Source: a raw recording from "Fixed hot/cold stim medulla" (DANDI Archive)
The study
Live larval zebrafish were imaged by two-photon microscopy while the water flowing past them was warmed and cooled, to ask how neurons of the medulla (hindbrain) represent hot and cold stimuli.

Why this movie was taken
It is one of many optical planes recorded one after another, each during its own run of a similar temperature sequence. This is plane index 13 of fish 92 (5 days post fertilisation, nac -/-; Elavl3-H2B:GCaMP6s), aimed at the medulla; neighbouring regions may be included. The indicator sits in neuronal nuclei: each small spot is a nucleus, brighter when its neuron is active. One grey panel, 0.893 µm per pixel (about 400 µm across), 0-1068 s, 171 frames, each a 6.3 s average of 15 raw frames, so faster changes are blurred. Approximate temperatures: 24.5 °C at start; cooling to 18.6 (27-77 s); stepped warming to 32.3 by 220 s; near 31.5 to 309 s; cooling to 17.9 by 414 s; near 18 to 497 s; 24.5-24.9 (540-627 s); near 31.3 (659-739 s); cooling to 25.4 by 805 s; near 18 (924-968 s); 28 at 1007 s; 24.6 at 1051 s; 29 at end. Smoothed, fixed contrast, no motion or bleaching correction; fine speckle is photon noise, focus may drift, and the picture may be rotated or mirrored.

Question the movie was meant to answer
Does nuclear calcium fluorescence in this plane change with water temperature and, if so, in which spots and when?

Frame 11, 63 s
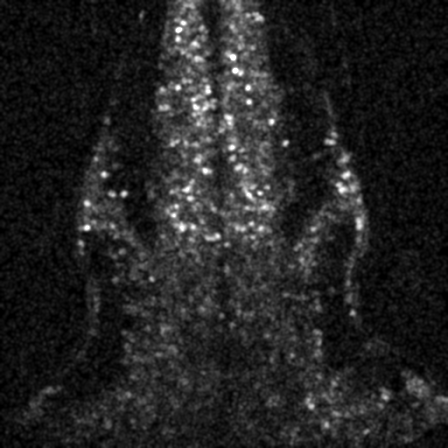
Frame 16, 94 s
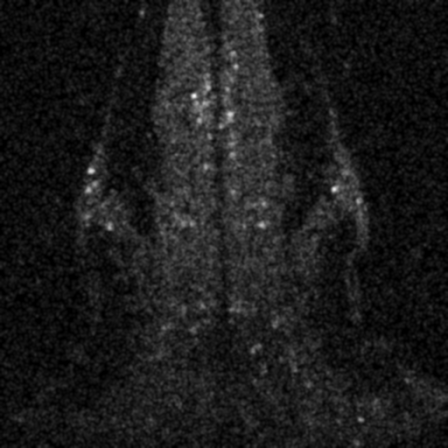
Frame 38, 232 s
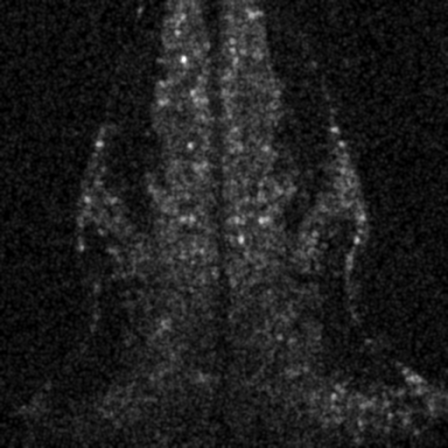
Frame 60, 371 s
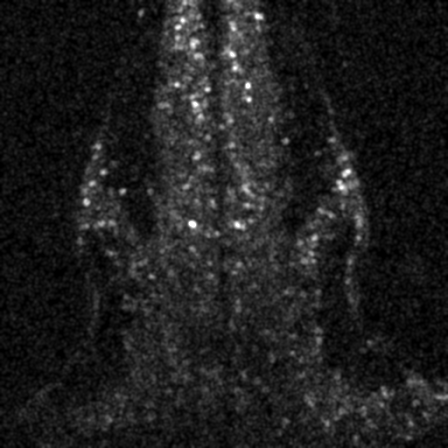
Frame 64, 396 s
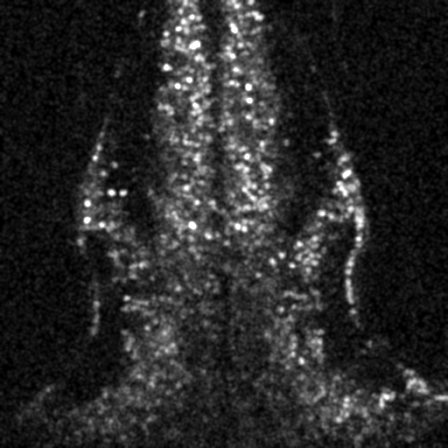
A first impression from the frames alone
A single neuron outside the medullary column lights in every cooling, including the mild one, and often before the dense population. Frames: it is lit at 57-63, 364-371 and 427 s, already faint at 848-854 s, strong at 880 s when the columns are nearly silent, still bright at 905-911 s, and fading by 917 s as its neighbours surge. The notes also record it at 1043-1049 s, during the small fall from about 28 to 24.6 °C. It is dark in the hot frames. Inference: it signals falling temperature with a low threshold and adapts, unlike the dense column population, which appears only late in deep cooling. Its isolation suggests a displaced or ganglionic neuron, possibly close to the sensory input; its identity is unknown. It is one cell, and the tissue slides with temperature.

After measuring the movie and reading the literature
One hindbrain neuron signals early cooling, then adapts
In one young zebrafish, a single isolated neuron beside the hindbrain cell column brightened in five of seven coolings, usually before most strongly cold-responsive cells in the same picture, and went quiet in both periods when the water stayed cold.

What could not be tested comes first. Axial focus was not measured, the cell was not recovered in two other planes of the same fish (0 of 2), there is one run, and tail movement is not available. The cell's identity and the cause of its response are therefore open.

What is seen is a single nucleus in the dark band between the right-hand cell column and the lateral wedge. It is isolated, about 12 µm from its nearest neighbouring ROI, and 36 control discs in the same band stay flat while it brightens. It is clear in 5 of 7 coolings. It is absent in the fall from 24.8 to 23.8 °C, and shows only one frame at the end of the fall from 29.9 to 27.7 °C. So the claim that it lights in every cooling is too strong.

It tends to come early. Against 67 strongly cold-responsive spots, its onset precedes the median in 3 of 3 deep coolings; 0 to 16 % of those spots start earlier, depending on the cooling, or 4 to 7 % by a half-maximum measure. It returns near its floor in 2 of 2 holds at 18 °C, although the water is at its coldest. Within the last long cooling it is silent from 31 to about 26 °C, then climbs during a very slow drift.

An adapting cold response below about 25.5 °C describes this best, with held-out R2 of 0.45; a cooling-rate response with the same gate does nearly as well, 0.37. Absolute cold and ungated cooling rate do not. A brief event at 28 °C, a small rise without cooling near 610 s and the missing response to one slow fall are not explained.

Could the recording make this? Averaging 15 frames into 6.3 s blurs onset times by about one frame, but the leads over the median are 13 to 100 s. Smoothing and fixed contrast cannot make one spot follow cooling while controls stay flat. This is a single plane without projection, so thermal drift matters most. Lateral displacement does not explain the signal, since it is bright and dark at comparable shifts; axial drift remains a rival.

ROIs with similar traces occur in 4 of 5 other movies, but 41 of those 55 ROIs are in one plane of fish 94, and no false-positive rate was measured.

The record reports no results. The nearest paper opened, PMC10310322, already describes cooling-responsive zebrafish neurons over slow timescales; left as new is the early, adapting, gated response of one medullary cell. This is a new example of a known kind.

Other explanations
1. Thermal drift carries the nucleus in and out of focus (about 15 %). For: y-shift follows temperature, up to 3.7 px, and correlates -0.46 with the signal; the cell is missing in planes 10 and 15, so it may be axially confined. Against: at comparable lateral displacement it is bright (first cooling, -2.95 px, 0.378) or dark (18 °C holds, -2.01 and -2.43 px, 0.024 and 0.030); near zero displacement it is bright in the slow drift (+0.13, 0.135) and dark at neutral (-0.33, 0.029). Axial focus was not measured.
2. Absolute cold coding: poor fit, dark in both 18 °C holds. Unlikely, under 3 %.
3. Ungated cooling-rate coding: poor held-out fit (0.07); silent in fast 31→26 °C cooling. A rate response with a temperature gate is not excluded and is part of the best explanation.
4. Motor- or arousal-linked activity during cooling (about 10 %): not testable, no tail data. The 192 s and 606-619 s activity would fit.
5. Flow or valve mechanosensation: not testable here; under 5 %.
6. Temperature effect on GCaMP brightness: against it, gap controls are flat and the cell dims while the water stays cold; gap controls contain few nuclei, but cold-responsive nuclei nearby have other time courses.

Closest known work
Nearest opened: PMC10310322 (opened by passages), larval zebrafish thermoregulation imaging with MINE. Same: functional clusters include cells responsive to cooling over slow timescales and hindbrain cells computing rate of heating; adapting neurons are discussed. Differs: the cooling cluster is forebrain-enriched, and the passages read do not describe a phasic cold response limited to below about 26 °C at the medulla margin. What is left as new is only that single-cell description.
PMC12151342 (opened by passages): larval zebrafish, temperature change and behaviour; no medullary cold cell type in the passages.
PMC10624821 (opened by passages): fly neurons with transient responses to heating or cooling independent of absolute temperature, contrasted with non-adapting cold neurons. Same phasic-sustained split; differs in animal, both directions, no gate.
PMC9831669 (opened by passages): mouse dorsal-horn interneurons controlling cold sensitivity, with input from rapidly adapting fibres also activated by cooling; no comparable temperature imaging in the passages.
PMC4843090 (opened, no passage matched; opening text only): insect thermoreceptors excited by cooling.
PMC5985529: attempted, not in the collection. PMC10849089: the id returned an unrelated paper, so that zebrafish thermal-navigation paper was not read.
From memory, a lead only: mouse spinal imaging in which cold cells respond to change and adapt.

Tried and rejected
Drift as sole cause: rejected for lateral displacement only, axial not measured. Absolute cold, ungated cooling rate, column mean: poorer fits. Same cell in planes 10 and 15: ROIs near the position correlate at most 0.35 and do not share the pattern. Left-side mirror partner: ROIs at x 134-157 correlate at most 0.33, none found. Neighbouring late spot (283,192) as the same cell: rejected, about 50 px away and both visible in frame 167. First motion-correction script failed and was rerun.

